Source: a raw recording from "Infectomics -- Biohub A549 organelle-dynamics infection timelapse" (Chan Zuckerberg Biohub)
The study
The archive films live A549 human lung adenocarcinoma cells carrying fluorescent reporters, in 3D over time on a combined label-free and light-sheet microscope, uninfected or given Zika or dengue virus. With this marker there are 45 dengue fields in five wells and 9 uninfected fields in one well. Fields of one well can overlap, so they are not independent replicates.

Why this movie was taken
It is one of the dengue fields (MOI 5), not chosen for what it shows, and may be uneventful. Left panel: fluorescence, green = SEC61B (endoplasmic reticulum), magenta = pAL40 (viral infection reporter). From general knowledge, not the record, such sensors are anchored in the endoplasmic reticulum and move into the nucleus once cut by the viral protease. Right panel: label-free phase of the same field, one plane. There are 67 frames, 30 min apart, from 3 to 36 h after infection (taking the archive's 'hours post perturbation' as the first frame); 0.227 µm per pixel. Fluorescence is a projection that may not span the cells' whole depth, shown with gamma 0.7 and fixed contrast; the brightest parts can saturate. Bleaching, drift and focus are not corrected.

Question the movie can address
Do the distribution and brightness of the infection reporter and the ER marker, and the shape and number of the cells, change over these hours, and if so when and in which cells?

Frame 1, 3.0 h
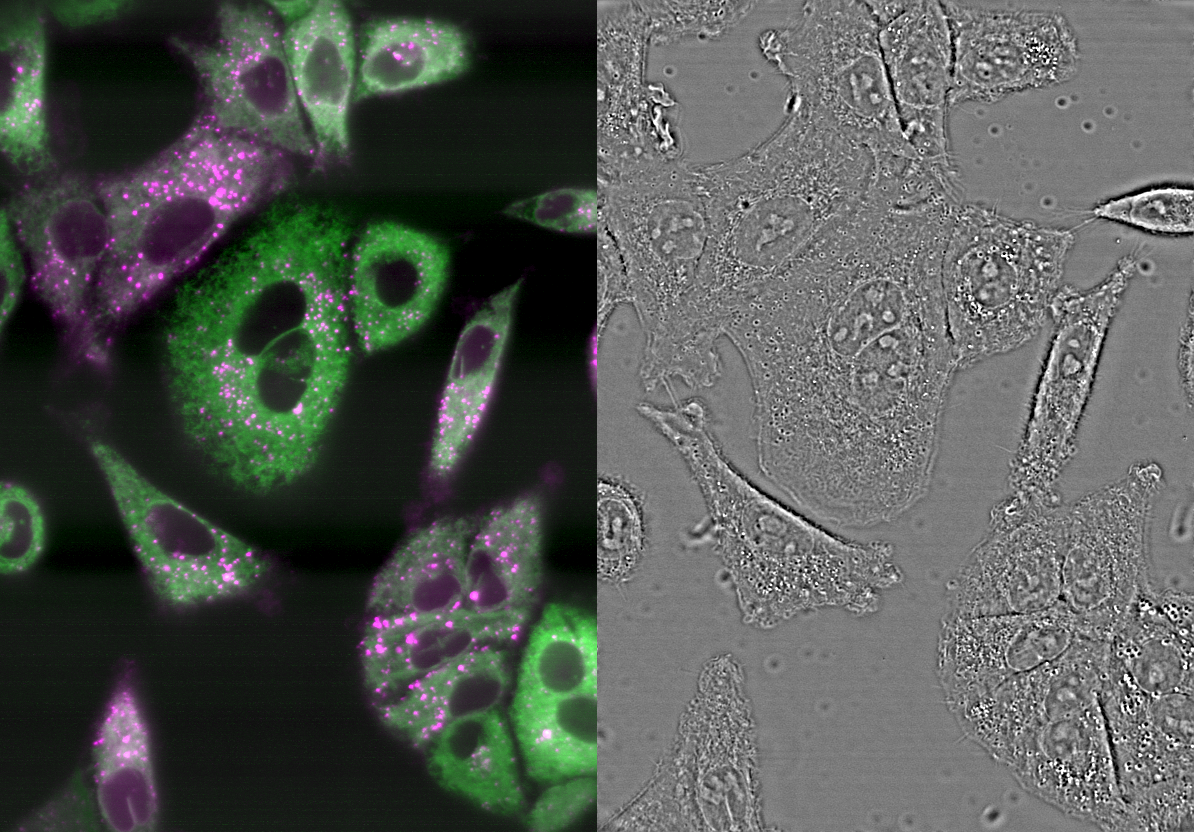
These are A549 lung adenocarcinoma cells, and the organelle under watch is the one dengue virus depends on. SEC61B is a small subunit of the ER translocon, the channel that threads new proteins into the membrane. From other work, dengue enters by endocytosis, releases its RNA after acid-triggered fusion, and has it translated at the ER into one polyprotein, which host proteases and the viral NS2B-NS3 protease cut. Replication then remodels ER membrane. If pAL40 works as such sensors generally do, protease activity would free it to enter nuclei, so the movie asks which cells switch, when, and whether their ER and shape change too.

At 3 h the cells show no clear sign of viral protease activity. In every cell where it can be judged, the reporter is weaker in the nucleus than in the cytoplasm, where it forms bright puncta over a diffuse haze; the puncta may be lysosomes or reporter aggregates. The faint nuclear signal in strong expressers could be out-of-focus cytoplasm or uncut leak. SEC61B fills the cytoplasm and rims the nuclei, with a membrane sheet between the paired nuclei of the large central cell. Both markers vary widely between cells, so each cell must serve as its own baseline. Most cells are spread and attached, with distinct nucleoli.

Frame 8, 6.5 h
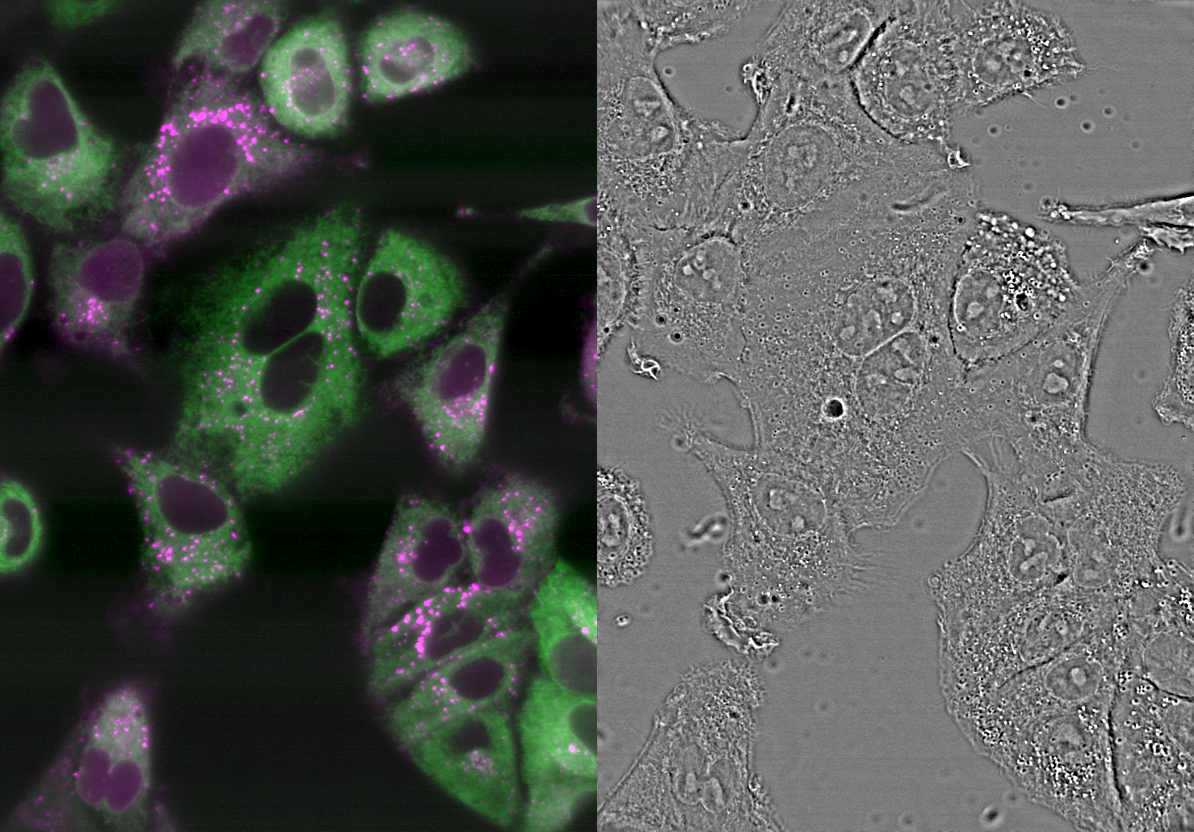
The cells are mainly crawling and reshaping, with no unambiguous protease switch yet. The slender cell beside the binucleate cell shortens and spreads into a flat polygon by about 5 h. The triangular cell holds its pointed shape until about 5.5 h, then pulls in its long tail and extends a broad, fibre-edged margin. This looks like ordinary motility. No followed cell clearly divides or dies.

The reporter deserves watching in the two strong expressers beside the binucleate cell. Their nuclei gain on the diffuse cytoplasmic signal, and in the smaller cell the nucleus now looks at least as bright as the surrounding haze. Early cleavage is possible, but flattening, focus or reporter leak could also do this, and both nuclei of the binucleate cell stay dark. Puncta in these expressers gather beside their nuclei, probably by inward transport along microtubules, as lysosomes would. SEC61B in the binucleate cell becomes somewhat dimmer and patchier, which could be ER spreading thinner or bleaching rather than viral remodelling.

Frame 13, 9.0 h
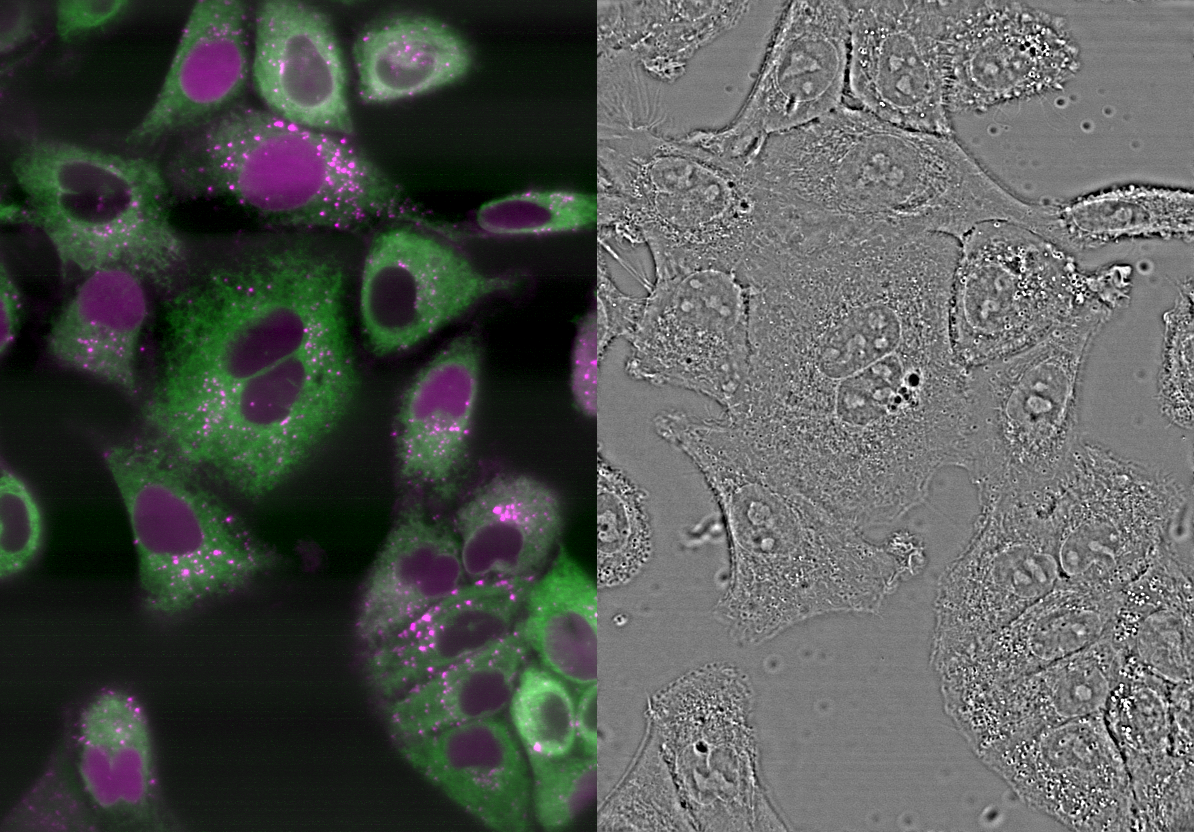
Reporter is now building up in the nuclei of many cells, the first convincing sign of the switch expected if viral protease is cutting it. In the large strong expresser above the binucleate cell, nuclear signal more than doubles between 7.5 and 9 h and overtakes the surrounding haze at about 8.5 h. In the cell above it the haze falls by about a third as the nucleus fills, so relocation fits better than greater expression alone. The slender cell beside the binucleate cell, the triangular cell below it and the lobed nuclei of the isolated lower cell follow the same course. A similar ER-anchored sensor began moving at about 8 h in dengue-infected U2OS cells and not in mock-infected ones [PMC9640912], and nuclei in uninfected fields of this dataset stay darker than their cytoplasm, so general leak is unlikely.

The response is uneven: the island nuclei gain less, the binucleate cell's nuclei become only faintly positive, and its compact ER-rich neighbour stays dark. Puncta persist even in responders, so they probably hold a separate, perhaps lysosomal, pool. SEC61B shows no consistent matching rearrangement.

At the island's edge, one cell rounds by 8 h and two compact cells lie there by 9 h, probably a division, though partly out of view.

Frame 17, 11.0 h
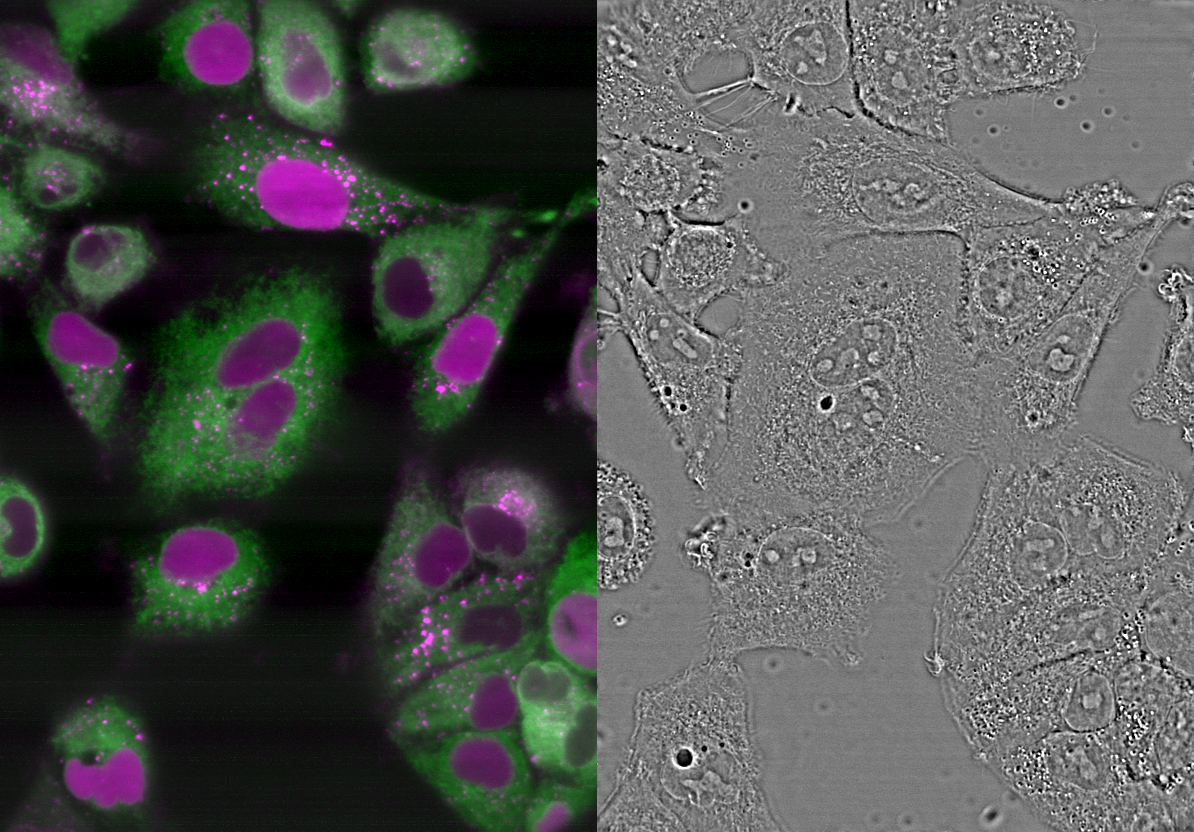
The switch is spreading and deepening. The strong expresser above the binucleate cell, the slender cell beside it, the triangular cell below it and the lobed-nucleus cell all keep gaining nuclear reporter, and by 11 h their nuclei are about two to three times as bright as the haze, as expected if newly made sensor is cut and imported. The binucleate cell's nuclei brighten together, consistent with both importing from one shared cytoplasm, and island nuclei rise more slowly. The ER-rich neighbour is still darker in the nucleus than in the cytoplasm, but its nuclear signal has about doubled since 9 h while its haze is unchanged, so it looks late rather than uninfected. SEC61B still marks a largely continuous ER, without consistent remodelling.

A dark-nucleus cell beside the strong expresser rounds up by 10.5 h, held by retraction fibres, with ER excluded from its centre, and two small daughters lie there by 11 h. This division shows the cell cycle still runs in at least one non-switched cell.

At 10 h, two clear vacuoles at the binucleate cell's margin displace ER and then shrink within an hour, perhaps macropinosomes.

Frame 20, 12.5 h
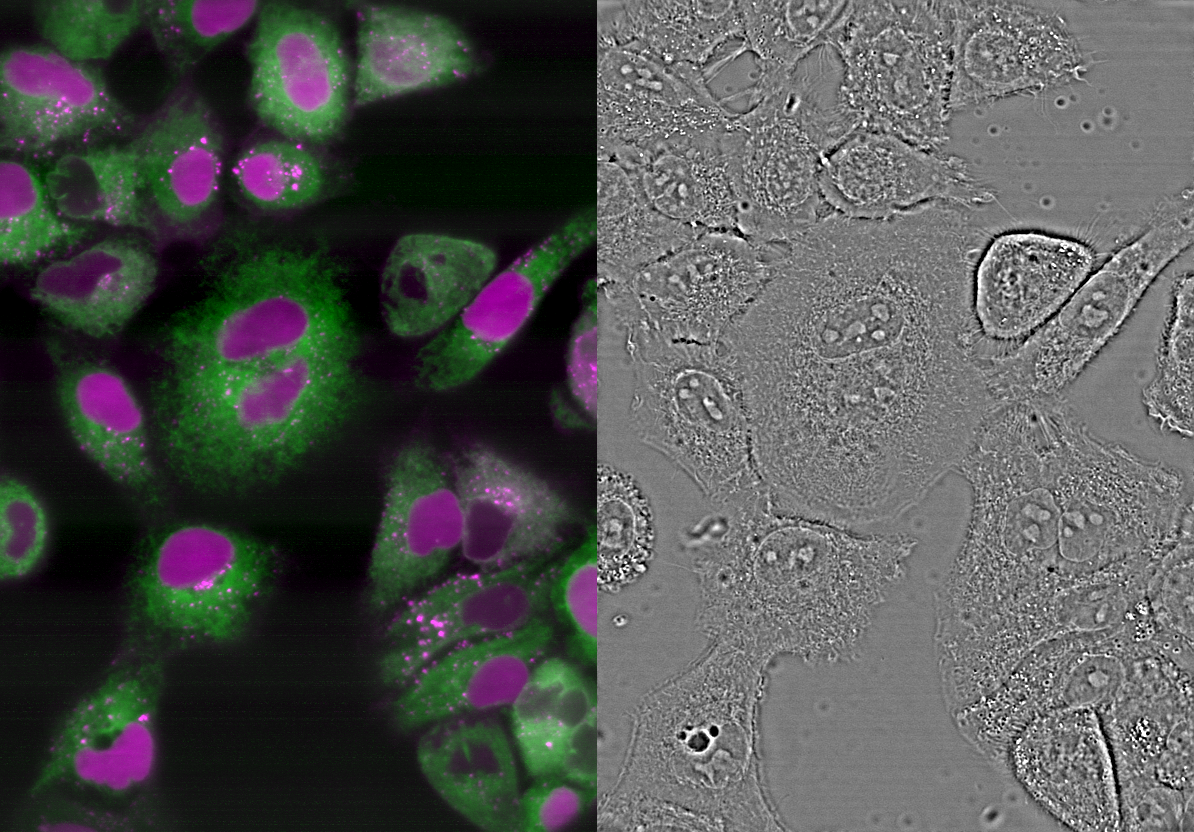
Mitosis now tests what the nuclear reporter is. The strong expresser above the binucleate cell, whose nucleus was full of reporter at 11.5 h, contracts into a refractile body by 12 h. Its nuclear pool spreads through the cell, leaving a dark patch, probably chromosomes, that also excludes SEC61B. By 12.5 h two daughters each have a reporter-filled nucleus. Release when the envelope opens and reconcentration within about 30 min fit a soluble, import-competent fragment rather than one tethered to ER or bound to chromatin. That supports cleavage without proving that viral protease did it, and shows that a switched cell can still divide. Puncta persist throughout and pass to both daughters.

The ER-rich neighbour crosses over late: its nucleus overtakes its haze at 11.5 h and is about 1.4 times as bright at 12 h. It then looks mitotic at 12.5 h, as does an island cell whose nuclear reporter has dispersed. Loss of nuclear signal there therefore need not mean reversal.

The binucleate cell's nuclei and an upper-left nucleus keep gaining reporter. The 11 h daughters flatten with lobed, still weak nuclei.

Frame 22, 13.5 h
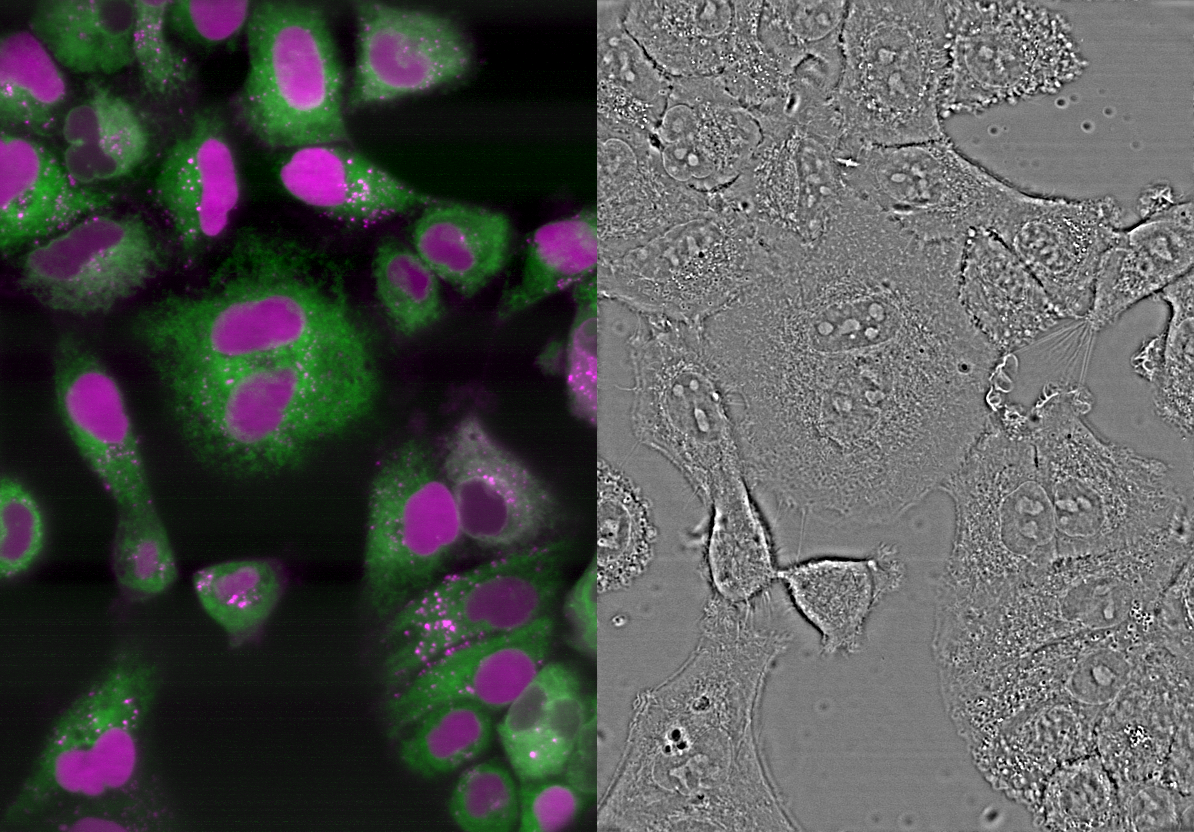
Three divisions finish in this hour, and each supports the reading of a soluble, re-importable reporter. The cell below the binucleate cell, its nucleus full of reporter at 12.5 h, is rounded by 13 h with that pool dispersed around a dark, probably chromosomal, patch. By 13.5 h it has two separating daughters, whose small nuclei are only partly refilled. The mitotic island cell splits by 13 h, and both daughter nuclei regain reporter by 13.5 h.

The ER-rich neighbour also divides by 13 h, and its daughters' nuclei are clearly positive by 13.5 h. Its nucleus had already overtaken its cytoplasm before it rounded, so late cleavage explains this better than uncut reporter trapped when the envelope reformed. In contrast, one island cell keeps a dark nucleus directly against a bright neighbour, so switching remains cell-specific.

The strong expresser's daughters spread with intensely filled nuclei. Switched cells therefore keep cycling, and SEC61B shows no consistent remodelling beyond mitotic exclusion and recovery.

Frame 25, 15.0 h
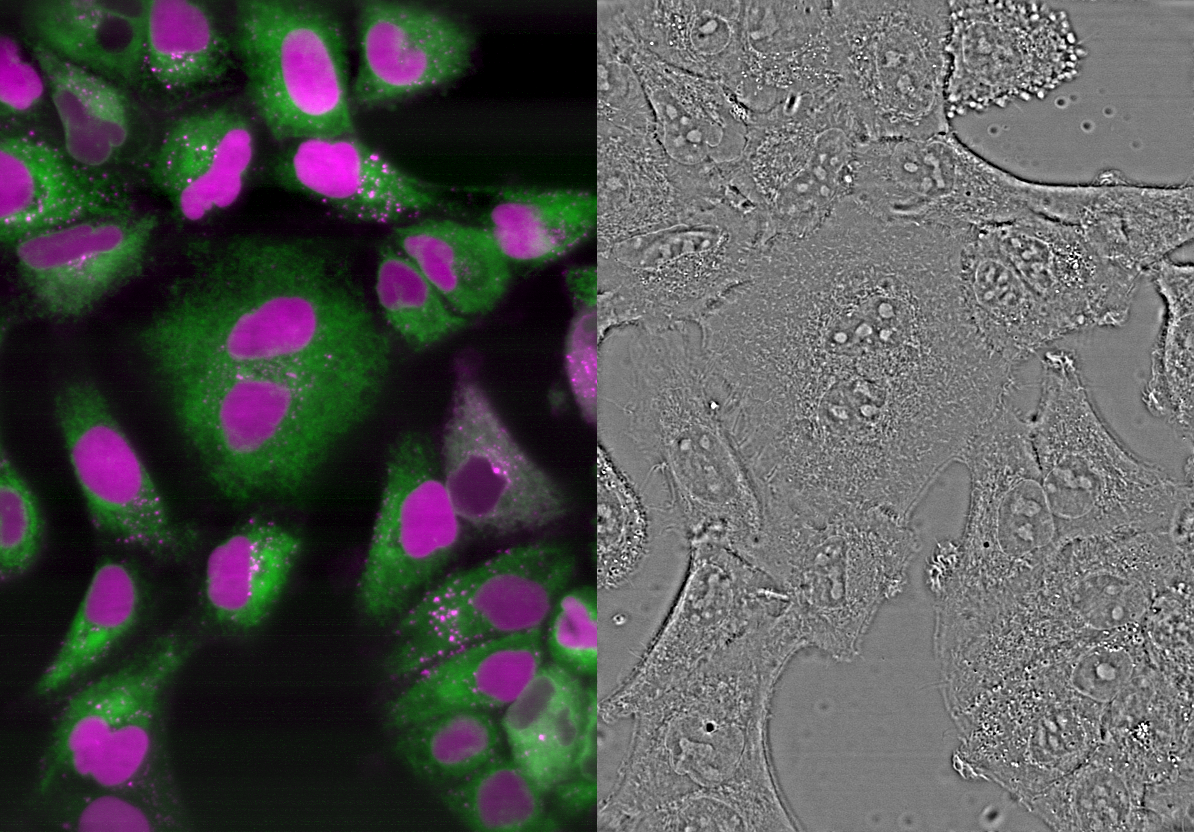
The switch is still deepening in slow responders, and the clearest gain is in the cell at the top of the free edge. At 13.5 h its nucleus was only about one and a half times as bright as a strong cytoplasmic haze; by 15 h the nucleus, now notched, is more than three times as bright and the haze has roughly halved, as expected if ER-held sensor is being cut and imported. The flat-nucleus cell upper left of the binucleate cell gains in the same way. The binucleate cell's lower nucleus nearly catches up with its brighter twin, consistent with import from a shared cytoplasm.

The slender cell, filled since about 11 h, crawls from beside the binucleate cell to the upper-right edge of the view. Its nucleus looks paler on the way, probably because ER overlies it, and is bright again by 15 h.

The daughters below the binucleate cell refill their nuclei mostly by 14 h, then flatten over the next hour, so import recovers before cell shape. The ER-rich neighbour's daughters gain more slowly.

The dark island cell keeps its haze and an excluded nucleus beside a full one, an internal contrast that argues against general leak. SEC61B in the binucleate cell looks smoother and more even, probably from spreading or focus rather than viral remodelling.

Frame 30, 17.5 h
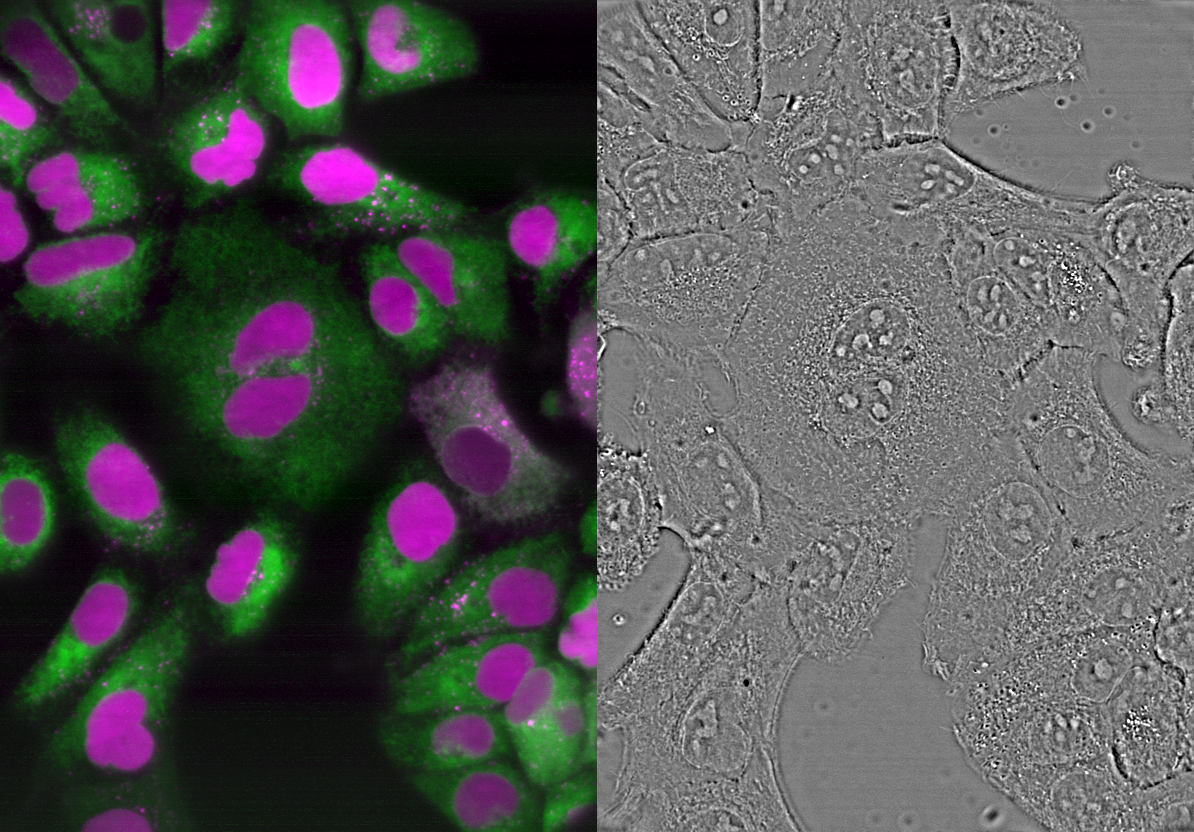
The switch is reaching late cells, and the binucleate cell's two nuclei now match. In the flat-nucleus cell to its upper left, already positive at 15 h, nuclear reporter climbs further and the remaining haze clears, leaving mainly SEC61B around the nucleus by 17.5 h. A hazy cell inside the island crosses over: its nucleus, darker than its cytoplasm at 15 h, is about twice as bright by 17.5 h. Both fit delayed cutting of ER-held sensor. The hazy cell at the island's upper edge still has a nucleus slightly darker than its haze, and one at the top left also excludes reporter, so cells remain unsynchronised.

A left-edge cell with a full nucleus repeats the mitotic test: reporter disperses by 16 h, the cell rounds on retraction fibres by 16.5 h, and two daughters have refilled nuclei by 17 h.

SEC61B dims across the spreading binucleate cell but stays concentrated between its nuclei, which draw closer. A spreading binucleate cell in an uninfected field dims too, so thinning or bleaching is likelier than viral remodelling.

